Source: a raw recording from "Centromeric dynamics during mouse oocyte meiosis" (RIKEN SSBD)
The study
Confocal time-lapses of mouse oocytes in meiosis, on SUMO, PIAS ligases, Sgo2 and PP2A at centromeres, and on centromeric cohesion.

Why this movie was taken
It is one of several recordings of oocytes expressing a CENP-C fusion, either mNeonGreen-PIAS1-CENP-C in Sgo2-/- oocytes (as here) or mNeonGreen-CENP-C in Sgo2+/+ oocytes; CENP-C targets the fusion to kinetochores. Left panel: green is mNeonGreen-PIAS1-CENP-C; magenta is not named for this set and is probably H2B-mCherry (chromosomes). It is a maximum projection of 21 planes 1.2 µm apart, so depth is lost and objects can overlap. Right panel: transmitted light, middle plane only. Field 30 µm, 0.068 µm per pixel; 398 frames about 1.81 min apart, 0 to 717.2 min. The meiotic stage at the first frame and any drug or stimulus are not recorded. Three frames are missing and black. Whole-field jumps are probably microscope re-centring. Images are smoothed, gamma 0.8, with fixed contrast per channel; bleaching is uncorrected, so dimming need not mean loss of protein.

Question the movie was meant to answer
Probably, how do kinetochores and chromosomes behave over time during meiosis in an Sgo2-/- oocyte expressing PIAS1 targeted to kinetochores?

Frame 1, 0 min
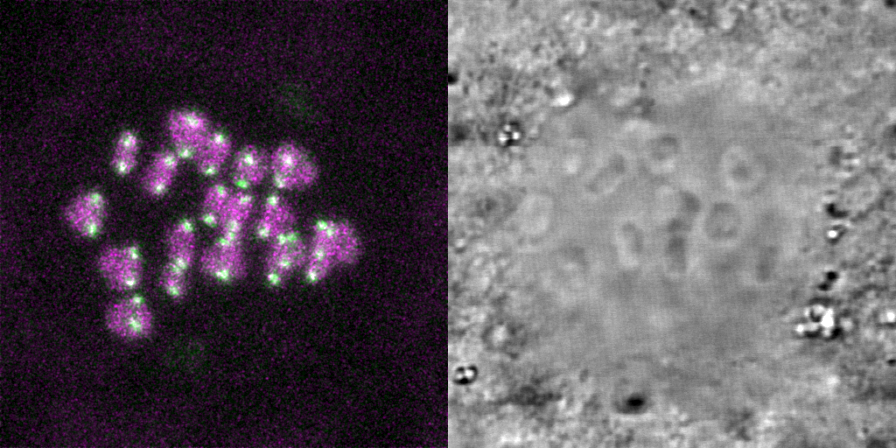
A mouse oocyte in meiosis I normally carries 20 bivalents, each a pair of homologous chromosomes held together by chiasmata and arm cohesion. The two sister kinetochores of each homolog act as a unit, so a spindle can pull homologs apart while sisters stay joined. In other work, Sgo2 brings PP2A to centromeres and shields the cohesin subunit Rec8 from separase; without it, sister chromatids usually come apart once anaphase I removes cohesin. This oocyte lacks Sgo2 and carries the SUMO ligase PIAS1 tethered to kinetochores through CENP-C, so the movie probably asks how kinetochores and chromosomes behave with that ligase in place.

The chromosomes are condensed and look like bivalents: many compact bodies carry PIAS1-CENP-C foci at opposite ends, so the fusion has reached kinetochores. They lie in a loose belt about 20 µm across, inside cytoplasm cleared of granules, as expected where a spindle excludes organelles. Two faint PIAS1-CENP-C patches flank the belt and may mark spindle poles, which would make several elongated bivalents roughly bioriented. I read this as prometaphase I, perhaps near metaphase; homologs have not separated. Overlap in the projection prevents a full count, and microtubules are unlabelled, so attachment is only inferred.

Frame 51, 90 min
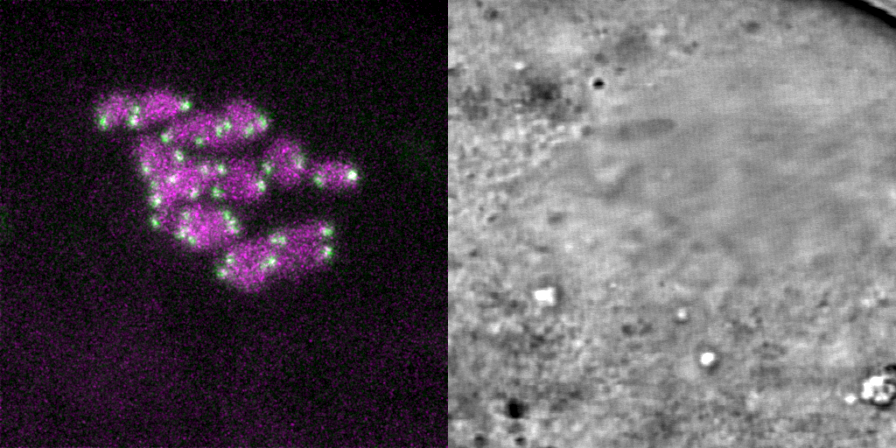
The spindle is probably lengthening and putting the bivalents under more tension, while the oocyte stays in prometaphase I. If the two faint PIAS1-CENP-C patches mark poles, the poles moved from about 18 to 28 µm apart by 51 min, then stayed roughly 26 to 29 µm apart in this projection. Meanwhile the bivalents gathered from a belt about 14 µm deep to one about 11 µm deep, with most kinetochore foci facing the two presumed poles and one or two bodies left outside. The whole belt then swung with the pole axis by 90 min. That shared turn supports the pole reading and suggests that microtubules link the bivalents as one unit, although tilt in depth could exaggerate the lengthening.

The bivalents remain staggered rather than forming a tight plate, and no homologs have visibly separated. In other mouse oocytes, loss of Sgo2 impairs congression and lets bivalents stretch [PMC3816256], so both features may partly reflect the genotype. Some ends now show two foci about 1 µm apart, perhaps resolved sister kinetochores, but overlapping bivalents could look the same. The cortex has entered the field beyond one end of the spindle, consistent with spindle migration, though re-centring prevents measuring it.

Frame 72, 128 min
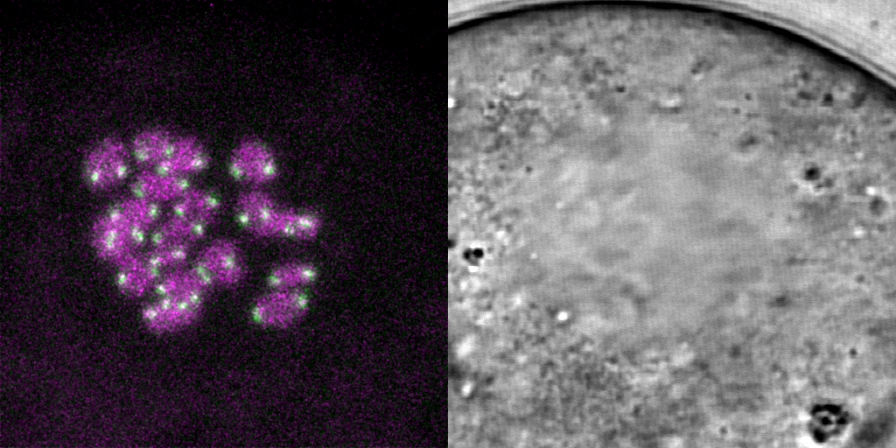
The spindle appears to be turning toward the viewer, so the bivalents, still intact in meiosis I, are increasingly seen along the pole axis rather than from the side. The presumed poles shrink from nearly 29 µm apart at 90 min to about 21 µm at 105 min, then fade into the chromosome area, while the belt changes from about 11 by 18 µm to a rounder field of 13 to 14 by 17 µm. By 103 to 112 min many bodies lie nearly parallel, each with a PIAS1-CENP-C focus at either end, as expected if homologous kinetochores are pulled toward opposite poles. Roughly 20 bodies can now be distinguished, which favours intact bivalents over separated homologs.

A doubled end seen at 90 min resolves into two neighbouring bivalents, so at least there it was overlap, not split sister kinetochores.

Two traceable bivalents shorten together, from about 3.5 to 4 µm between foci at 103 to 107 min to about 2.3 to 3.2 µm at 128 min. Loss of tension could do this, but tilt explains the shortening, the rounder outline and the converging poles at once. How tightly the bivalents are aligned therefore cannot be judged here: the wide spacing and the small group standing apart on one side could be uncongressed bivalents or a plate viewed obliquely.

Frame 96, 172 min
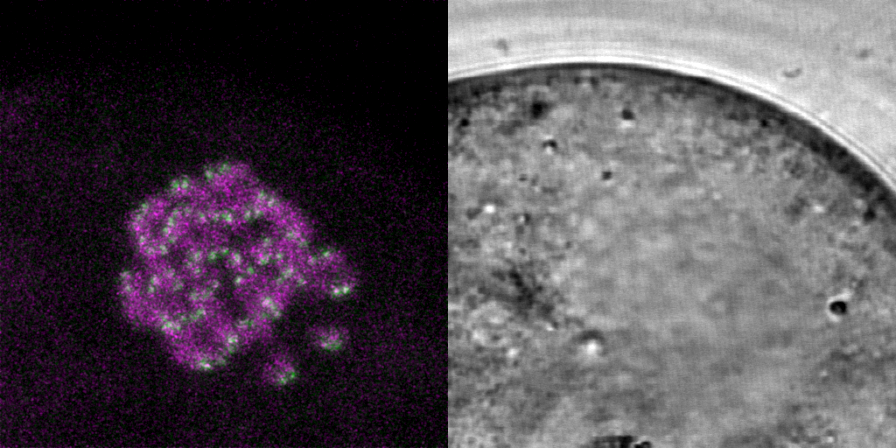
The oocyte has probably entered anaphase I, abruptly and within about 4 min. Up to 168 min about 20 bivalents remain, most with two PIAS1-CENP-C foci roughly 2 to 2.5 µm apart in projection. By 172 min these bodies are gone: chromatin has become a crowded mass with more, smaller foci, many in close pairs about 0.7 µm apart. Two small bodies beside it each carry such a pair. The likely cause is separase activation cutting arm cohesin and freeing homologs. In other mouse oocytes separase also individualizes sister kinetochores during anaphase I [PMC12436617], which would explain the paired foci without any loss of centromeric protection.

Both homolog sets may overlap along a spindle tilted in depth, so their separation is inferred; sudden crowding alone is less likely to multiply foci. Sisters have not visibly dispersed, although centromeric cohesion could already be weakened without Sgo2. The outlying pair may be homologs clearing the mass first, or laggards.

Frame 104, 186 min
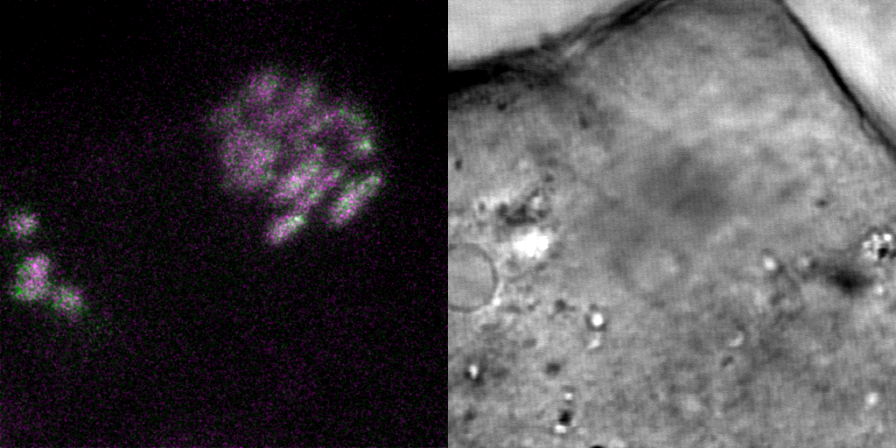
The oocyte is carrying out anaphase I, with homologs moving to opposite ends of the spindle, which confirms the separation only inferred at 172 min. By 179 min two neighbouring sets hold roughly 35 to 40 bodies in total, as expected for 20 bivalents split into dyads. Many keep two close PIAS1-CENP-C foci, so sisters mostly travel together despite the absence of Sgo2. This does not show that centromeric cohesin survives; shared movement could keep cut sisters adjacent.

The visible sets part from about 9 to at least 19 µm by 186 min, although a tilted spindle turning into view may contribute. The small bodies that stood outside the mass at 172 min become the outer, leading edge of one set.

That set, now rods aligned with the spindle axis, lies beneath a cortical protrusion, probably the forming first polar body. The rounded profile outside the cortex from 177 min may be the same bulge cut at another depth; cytokinesis is not yet visible.

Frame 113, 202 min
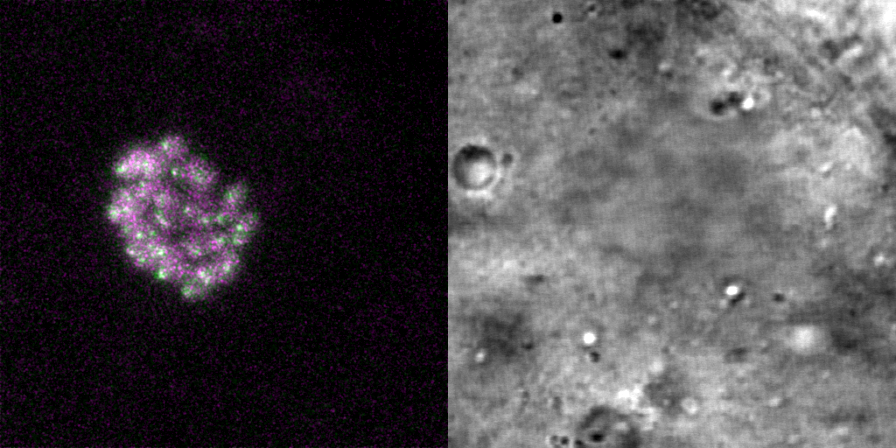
The oocyte is completing anaphase I and pinching off its first polar body. By 188 min the cortex folds inward on one side of the protrusion's base, probably an actomyosin furrow, and by 191 min a cortical boundary runs between the homolog sets. Full closure cannot be judged because the focal plane also shifted.

The sets move from about 20 to nearly 30 µm apart by 195 min, so the spindle midzone probably kept lengthening. The retained set looked like only a few bodies at 186 min because it lay partly outside the imaged volume. At 191 min it is a compact plate with many PIAS1-CENP-C foci along its poleward side. One small, thin body trails toward the polar body until 199 min; it may be a lagging dyad or a single chromatid.

By 202 min the retained set forms a ring about 10 µm wide with foci throughout, perhaps the plate turned face-on. Its chromosomes stay condensed, and no nucleus has formed, as expected when meiosis II follows directly.

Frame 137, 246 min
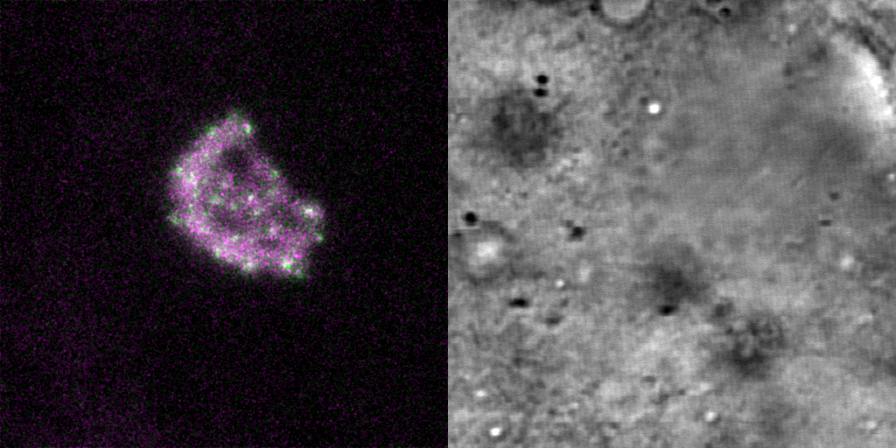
The oocyte has probably passed into the brief interval between meiotic divisions, and its retained chromosomes are rearranging slowly as one group rather than moving onto a metaphase II plate. The ring opens on its cortex-facing side by 217 min and by 246 min looks like a shallow cup about 11 µm across. Foci lie along its outer rim and across its middle, so the flat plate I suggested at 202 min was more likely a curved shell.

The cup's open side faces a granule-free zone reaching toward the cortex, probably spindle microtubules that exclude organelles. Chromosomes may be lining the surface of a reassembling meiosis II spindle, as they line the microtubule ball early in meiosis I; a remnant of the first spindle could look the same.

Individual chromosomes are harder to resolve by 238 to 246 min, through tighter packing, slight decondensation or tilt. No nuclear outline appears. Chromatids have not visibly scattered, but crowding here could hide separated sisters, so the state of cohesion without Sgo2 remains open.

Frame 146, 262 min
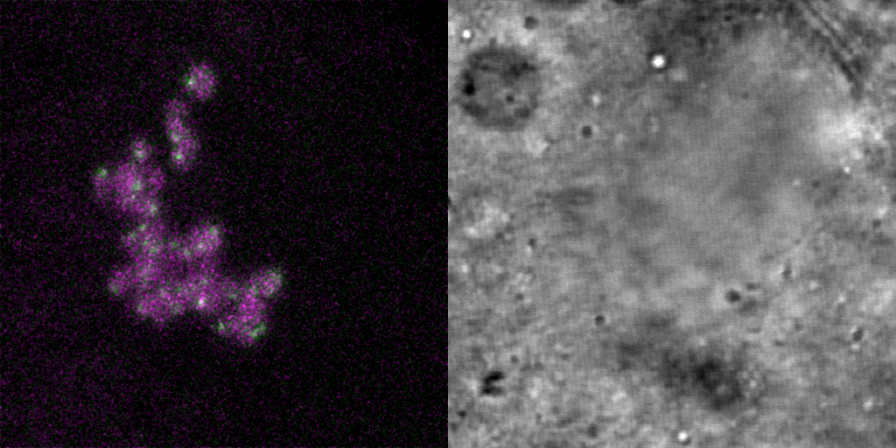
The retained chromosomes have suddenly stopped behaving as one mass and are separating from each other, probably as the oocyte enters prometaphase II. The curved shell stays compact through 253 min. By 257 min gaps open through it and a few bodies detach at one end. By 262 min clumps and small bodies spread about 19 µm, against roughly 12 µm at 246 min, and individual outlines are clearer. They still form an arc around the granule-free zone facing the cortex, consistent with microtubules there pulling or pushing them apart. In mitotic cells, Cdk1 and surface proteins such as Ki-67 control whether chromosomes cluster or disperse; rising Cdk1 activity could similarly loosen this group.

No plate has formed. Some loose bodies show only one clear PIAS1-CENP-C focus, as single chromatids would if cohesion were already lost without Sgo2. Dyads seen side-on, with their foci overlapping or one too dim, could look the same, and clumping prevents the count that would distinguish 20 dyads from 40 chromatids.

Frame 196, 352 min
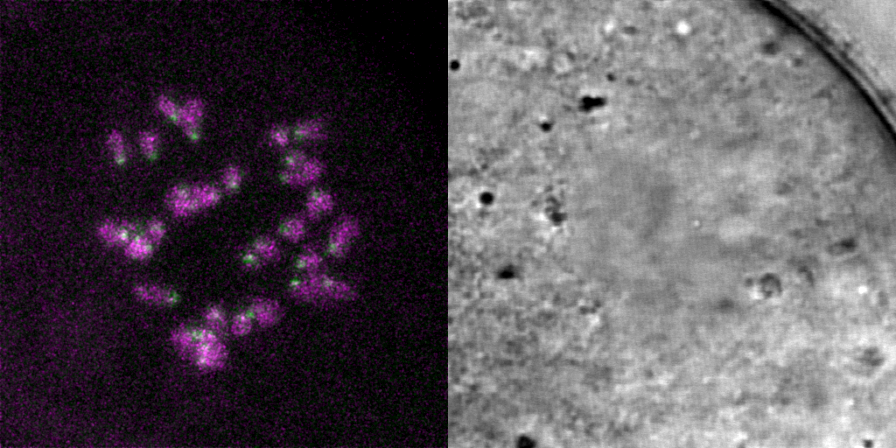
The retained chromosomes keep dispersing through prometaphase II and do not form a metaphase plate, probably because many sister chromatids have come apart and cannot biorient. By 276 min the clumps have mostly opened into separate bodies, and from 307 min onward these change places without gathering. At 352 min they encircle the granule-free zone, about 18 µm across, as if held on the surface of a microtubule array. Loosening itself is normal: in other mouse oocytes chromosomes individualize as prometaphase II begins and then congress in about 70 min [PMC6680117]. Here about 95 min have passed since loosening, so the failure to regather is the abnormal part.

Several isolated short rods carry one PIAS1-CENP-C focus at one end, often facing the interior. This fits single telocentric mouse chromatids, with kinetochores toward the spindle and arms outward. About 25 bodies are distinguishable, with clumps unresolved, too close to 20 dyads to settle the matter; the single-focus rods are the better evidence that at least some sisters separated without anaphase II. Touching pairs remain, so cohesion loss may be incomplete.

Paired sisters in anaphase I were therefore probably not securely joined; tethered PIAS1 does not seem to replace Sgo2's protection.

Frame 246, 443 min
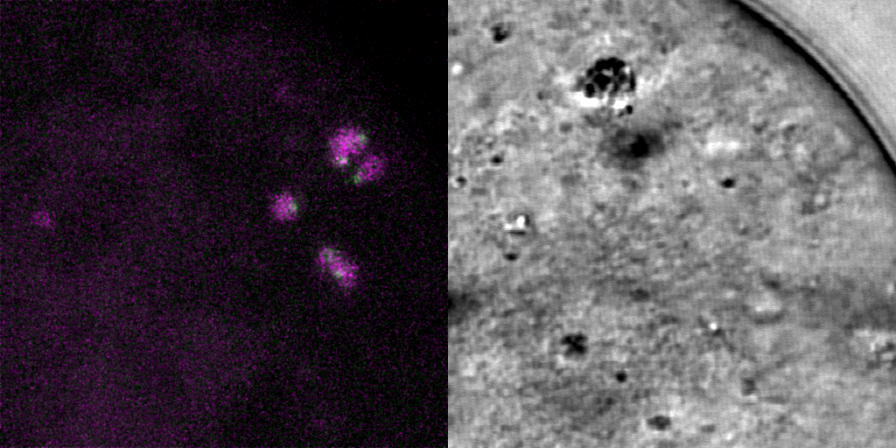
The oocyte remains in a prometaphase II-like state. Through 412 min its chromosomes are still condensed and scattered around a granule-free zone, with no plate and no ordered movement to two poles. They keep a spread of roughly 20 µm while exchanging places, and one or two stray several micrometres from the rest. Many are isolated, compact bodies with PIAS1-CENP-C at one end, often the end facing the cleared zone. This suggests that microtubules still engage kinetochores, but that chromatids without sisters cannot settle under balanced tension.

Visible bodies number only about 20 to 25 at most moments, so the count does not strengthen the case for complete sister separation; some may lie outside the imaged depth.

After 412 min about ten bodies remain in view at 428 min and only four clear ones at 443 min. Loss from the imaged volume is the likeliest explanation, since the transmitted-light plane no longer shows the cleared zone; chromosome destruction or anaphase II is not supported. The remaining bodies stay compact and keep their foci, so I see no sign of meiotic exit.

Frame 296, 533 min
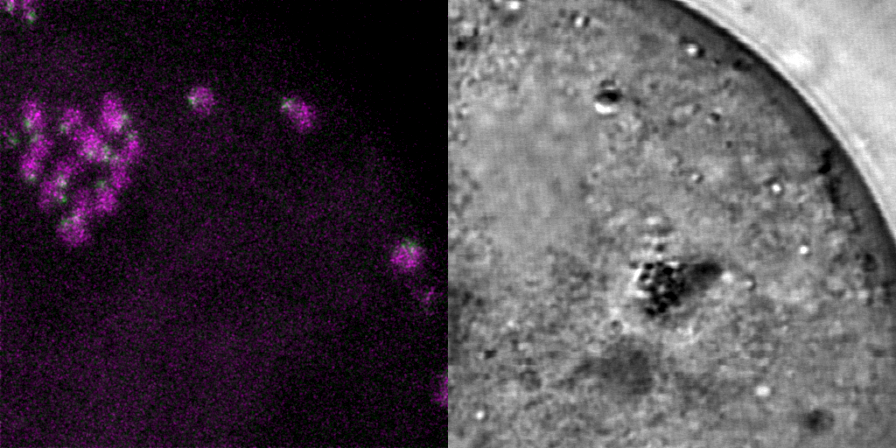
The oocyte remains arrested in a disordered, prometaphase II-like state, and its chromosomes now form two populations: a group held in the spindle region and several strays near the cortex. The group edges back into view from about 459 min and is plain by 471 min, confirming that the earlier drop was loss from the field or imaged depth. By 533 min about 15 bodies crowd into roughly 8 by 10 µm over a granule-free zone, probably still gathered by microtubules. Many lay nearly parallel at 488 min, suggesting a shared spindle axis, but no plate has formed.

Four strays already stand in a row within about 4 µm of the cortex by 468 min and appear closer to it by 518 min; some lie over 20 µm from the group. They are probably single chromatids that lost stable attachment, although not every stray shows only one PIAS1-CENP-C focus. Cortical actin flow may have helped carry them, but actin is unlabelled. A smooth band about 3 µm thick beneath the membrane appears abruptly between 459 and 461 min, together with a shift of the view, and varies in width afterwards. A change of focal plane is therefore its likeliest cause, and it is not evidence that the strays induced an actin cap.

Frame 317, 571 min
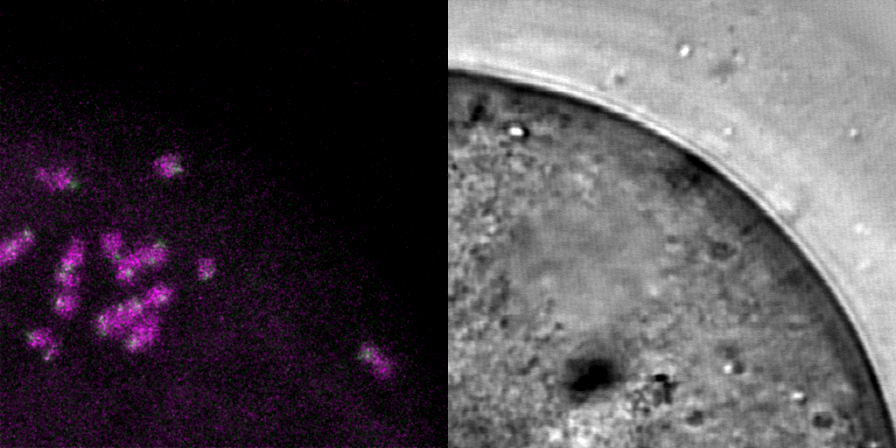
The oocyte stays in its disordered, prometaphase II-like state: the chromosomes around the cleared zone keep being repositioned without ever aligning. The crowded group loosens by 546 to 553 min, resolving into roughly 15 compact bodies around and over a granule-free area about 8 µm wide. By 571 min the group has broken into short rows and clumps with gaps between them, and several bodies lie at its edges, spread over about 14 µm. Microtubules probably still hold and push these chromosomes, but single chromatids lack a sister to pull against, so positions keep changing. Tilt may contribute to the rearrangement.

One stray near the cortex remains traceable, 14 to 18 µm from the group. Its PIAS1-CENP-C signal repeatedly sits at the end facing the group, as if its kinetochore were tethered to a long microtubule, though arm drag or chance could orient it too. The other cortical strays probably left the field, so their absence does not mean they rejoined. Chromatin remains condensed, with no sign of anaphase II or nuclear formation.

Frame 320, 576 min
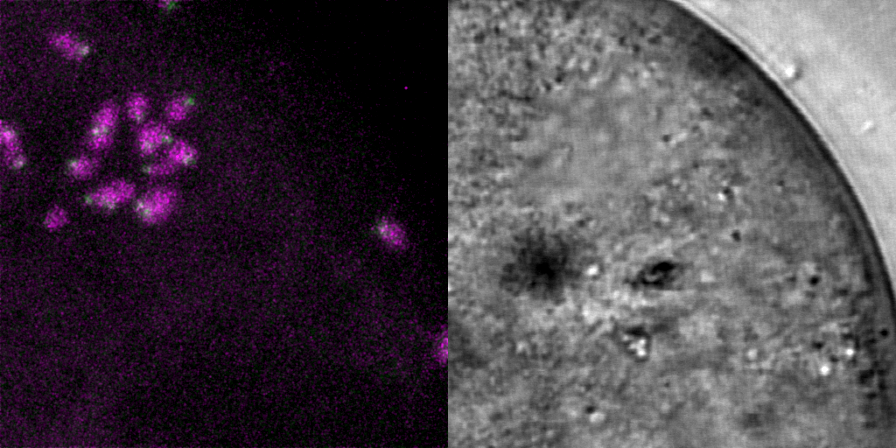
The oocyte is still held in its disordered, prometaphase II-like state, and the chromosomes only shuffle locally; most of the apparent travel is shared with the cortex and is probably re-centring. Relative to each other, the clumps seen at 571 min open within about 5 min into a rough ring of 8 to 10 compact bodies, about 7 µm across, around a chromosome-poor centre. Microtubules are probably repositioning them around a small spindle remnant or array, but nothing aligns.

The far stray stays about 18 µm from the group with PIAS1-CENP-C still facing it, which weakens chance as the explanation but does not prove a tether. Another body on the cortical side moves roughly 2 µm farther away by 574 min, then holds. A cortical stray comes back into view, supporting the idea that others had merely left the field.

Two small bodies beside the group disappear, one losing its chromatin signal before its focus. Movement out of the imaged depth is likelier than destruction.

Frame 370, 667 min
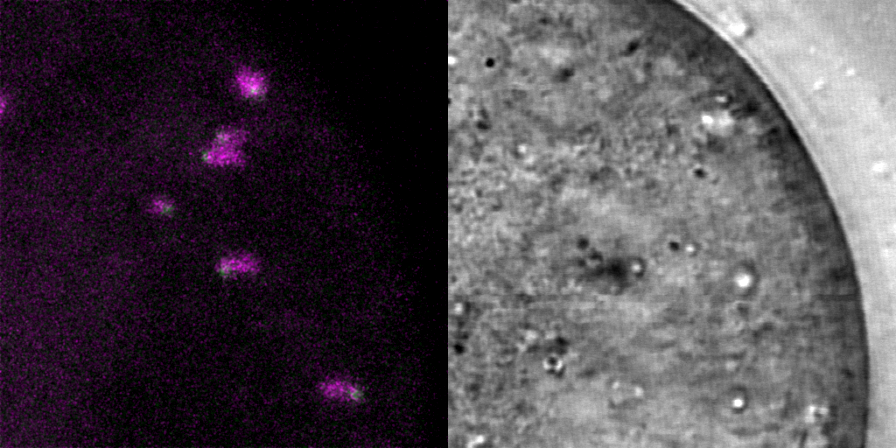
The oocyte still shows no sign of leaving its disordered, prometaphase II-like state, and its chromosomes remain divided between a gathered group and scattered bodies beneath the cortex. By 607 min the group packs into a column about 9 by 6 µm on the inner side of a granule-free zone over 10 µm wide, while four small bodies line its cortical side. If microtubules fill that zone, the array is larger than the "small spindle remnant" I suggested at 576 min. Chromosomes on both sides could mimic anaphase II, but no plate came first and the numbers are unequal; more likely they were pulled or pushed to opposite edges.

By 621 min the group and cleared zone are out of view together, again suggesting movement out of the imaged volume. The remaining five to eight bodies form a loose arc near the cortex through 667 min, shifting only locally. They stay condensed, several with PIAS1-CENP-C at one end, as detached single chromatids would.

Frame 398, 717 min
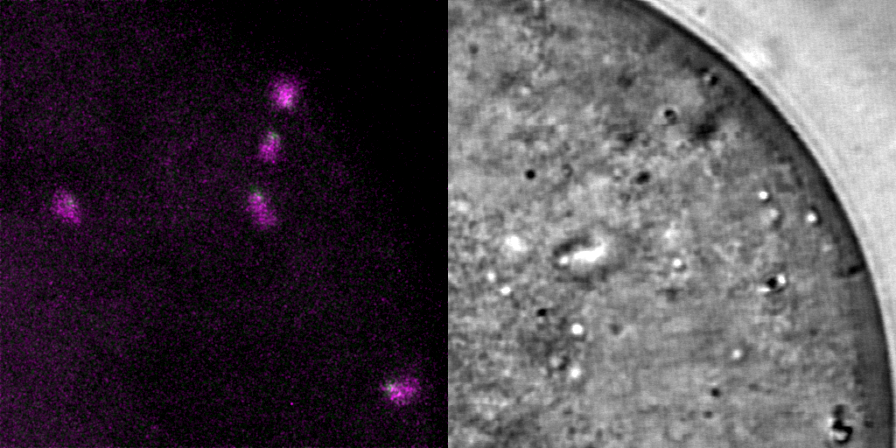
The oocyte ends the movie still in a disordered, prometaphase II-like state, about 7.5 hours after its chromosomes first dispersed. Cytostatic factor (Emi2 blocking APC/C) normally holds mouse eggs in metaphase II, so continued arrest is expected; the missing plate is the abnormality. Three to seven condensed bodies remain visible through 717 min, several with PIAS1-CENP-C at one end, as separated single chromatids would have. Their number rises and falls as the imaged region shifts, so no loss can be inferred, and the gathered group stays out of view.

The stray nearest the cortex, if followed correctly, turns its focus from the cortical side at 667 min to the inward side by 701 min. Such turning argues against a lasting kinetochore tether for this body, and suggests cytoplasmic flow or transient microtubule contacts. Its nearest visible neighbour lies about 11 µm away at first and 15 µm at the end.

No nucleus or anaphase II appears. Tethered PIAS1 evidently did not restore alignment, but this recording alone cannot separate its effect from Sgo2 loss.

